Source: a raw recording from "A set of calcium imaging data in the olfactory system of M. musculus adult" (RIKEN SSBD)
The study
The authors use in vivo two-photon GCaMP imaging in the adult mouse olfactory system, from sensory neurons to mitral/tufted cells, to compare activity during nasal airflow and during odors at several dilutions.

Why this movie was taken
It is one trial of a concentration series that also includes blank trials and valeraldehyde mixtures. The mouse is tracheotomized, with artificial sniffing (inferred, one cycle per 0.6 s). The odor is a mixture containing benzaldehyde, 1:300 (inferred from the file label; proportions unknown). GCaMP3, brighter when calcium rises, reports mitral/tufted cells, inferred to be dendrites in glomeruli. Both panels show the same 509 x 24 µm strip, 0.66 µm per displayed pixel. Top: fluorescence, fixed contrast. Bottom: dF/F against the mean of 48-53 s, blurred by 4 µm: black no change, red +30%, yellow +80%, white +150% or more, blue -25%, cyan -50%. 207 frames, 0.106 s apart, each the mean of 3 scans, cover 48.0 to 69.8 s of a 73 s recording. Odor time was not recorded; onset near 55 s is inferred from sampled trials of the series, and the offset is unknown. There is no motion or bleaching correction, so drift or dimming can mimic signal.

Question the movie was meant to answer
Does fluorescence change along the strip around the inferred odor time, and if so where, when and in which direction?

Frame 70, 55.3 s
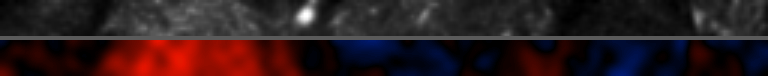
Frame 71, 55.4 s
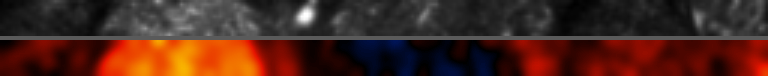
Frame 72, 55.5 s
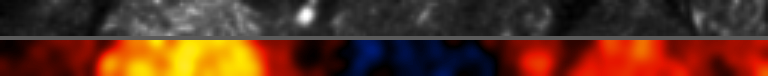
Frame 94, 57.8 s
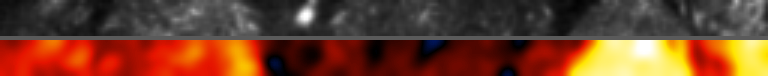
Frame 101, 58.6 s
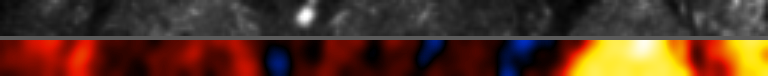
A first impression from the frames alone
One glomerulus responds, goes silent during presumed continued odor, then returns in growing sniff pulses after the drive falls elsewhere. Seen: dendritic calcium rises at 55.3 s to about 80-130% near 56 s, fades from about 57 s, and sits at or slightly below baseline with little sniff pulsing around 60-61.7 s. The second glomerulus keeps cycling above about 75% throughout. The others fall together near 61.4-61.8 s, and this glomerulus returns at 62.5 s, about two sniffs later, growing until about 64.4 s. Known: sensory axons can adapt or enter depolarization block at high drive, and glomerular interneurons can inhibit axon terminals and tufts. Inference: the tuft signals falling odor more strongly than sustained high odor. Losing the airflow pulse as well suggests that the sensory input itself is blocked, not only that the odor component has adapted.

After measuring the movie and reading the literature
Strong odor silences one glomerulus until odor falls
In one mouse, a unit of the brain's smell center answered strong odor briefly and then went quiet in 3 of 3 strong-dose trials while its neighbors kept responding; in 2 of those 3 it became active again after the odor drive dropped.

One glomerulus of mitral/tufted dendrites responded first to the 1:300 benzaldehyde mixture, then fell silent while its neighbors kept following every sniff. It rose at 55.3 s, peaked at +1.81 at 56.4 s, and sat at or just below baseline from about 59.7 to 62 s. The neighbors fell at 61.5-61.8 s, which I take as odor offset (inferred). About one sniff later, at 62.3 s, the silent glomerulus came back and grew to +0.84 by 64.5 s. The observation stands, with one correction: a patch about 230 µm away does the same.

Across the five trials of this one mouse, silence occurs in 3 of 3 strong-dose trials, and not at the weakest dose (0 of 1) or in the blank (0 of 1). Return above baseline occurs in 2 of 3; at 1:100 benzaldehyde there was none before the recording ended. The dose contrast is limited: there is one trial per condition, and only the valeraldehyde mixture has both a silencing and a non-silencing dose.

The pixel processing is unlikely to be the cause. Averaging three scans, blurring and dF/F act alike on the whole strip, and the gray panel shows the effect without dF/F. The strip is one thin section with no motion correction, and it drifts by up to 2.5 pixels in strong trials. But the bright soma stays steady, and the return repeats the onset's spatial pattern (r = 0.89).

The mechanism is not tested here. I infer that strong odor stops the sensory axons from spiking (about 70%). Below-baseline signal and a smaller background sniff pulse in 3 of 3 strong trials fit this. Several results do not fit simply. The pulse nearly vanishes only once. At 1:100 benzaldehyde it recovers to about 70% after offset although excitation does not return. At 1:100 valeraldehyde the glomerulus returns while its strong neighbor is still at +2.75. Inhibition within the bulb remains possible (about 20%), weakened because the strong neighbor is equally active at the weakest dose without silencing anything. A special detector of falling odor is not needed.

The effect is largely known. PMC11633753 reports that the most sensitive mouse glomerulus switches to complete or below-baseline adaptation at strong odor, with a rebound delayed more by stronger odor, and finds rapid adaptation already in sensory axons under GABA-B and D2 block. PMC8059884 shows concentration-dependent adaptation of glutamate input. The source paper could not be reached, so whether it plots this is unknown. What is left as new is the reduced background sniff pulse, and whether that pulse is airflow or trace odor is unknown, because the blank trial itself responds at 55.8-61.7 s.

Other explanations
1. Inhibition inside the bulb (feedforward, lateral, presynaptic), about 20% as main cause. For: other glomeruli are strongly active during silence; the left region is active only in the strong trials (0.4 to 0.9, against about 0 in Va8100) and falls just before G1 returns in Bz300 (61.75 then 62.28 s). Against: G2 is equally high in Va8100 (+2.9) without silencing G1; G1 returns with G2 still at +1.9; in Bz100 the left region falls to baseline but G1 does not return. PMC11633753 and PMC8059884 place similar dynamics in the input.
2. Transduction adaptation alone, about 8%. For: fade over several sniffs; return as drive falls could be partial recovery. Against: below-baseline level and loss of basal pulses.
3. Delivery pause: under 1%. G2, left and right stay high and sniff-locked from about 56 to 61.5 s.
4. Drift, focus, hemodynamics or processing: about 1%. Drift does occur in the strong trials (up to 2.5 px, largest after offset) and focus has no independent readout beyond the soma, but the change is confined to G1 and the far patch, keeps its pattern, and the soma is steady.
5. Contaminated line: the blank has its own response at about 55.8-61.7 s (G2 peak 1.5) from contamination or a flow change. It shows no silence or rebound, but it means the baseline pulse may be trace odor.

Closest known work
PMC11633753 (Sci Adv 2024), passages opened: nearest. Same: in mouse mitral/tufted tufts the earliest, most sensitive glomerulus switches from sustained to complete or below-baseline adaptation at strong odor (index 1.15 for 60-s stimuli), with a smaller peak and a rebound whose delay grows with dose; rapid adaptation also in sensory axons, explained by a depolarization-block model. Here the index is 1.02 (Bz300), 1.11 (Bz100), 0.96 (Va100), 0.59 (Va8100). Different: ethyl tiglate there; here other odors, GCaMP3, tracheotomy and artificial sniffing with sniff-resolved pulses. Left as new: the shrinking background sniff pulse, not seen in the passages I read.
PMC8059884 (eNeuro 2021), passages opened: glutamate input changes from sniff-locked to strongly adapting as concentration rises, matched by mitral/tufted calcium. No return after offset in the passages read.
PMC11908152 (preprint), passages opened: tuft responses that rise then fall with concentration, attributed to inhibition; supports rival 1.
PMC6397952, passages opened: mitral/tufted cells sensitive to concentration decrements.
PMC4585128, abstract only: habituation reflecting reduced peripheral input.

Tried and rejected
Motion or focus, saturation, repeated frames, delivery pause, presence in the blank: rejected as explanations. Fixed residual-odor threshold read from G2: fails across trials (G2 +1.9 at return in Bz300, +2.75 in Va100). A detector of falling odor: not needed; G1 responds throughout to the weakest dose, with no rebound. My 5-SD return test also flags Bz100 (63.13 s at a level of -0.10; the far patch at 66.62 s); I do not count these as returns because they stay below baseline. Searches for the source paper and the fly depolarization-block paper did not find them; one search was refused.

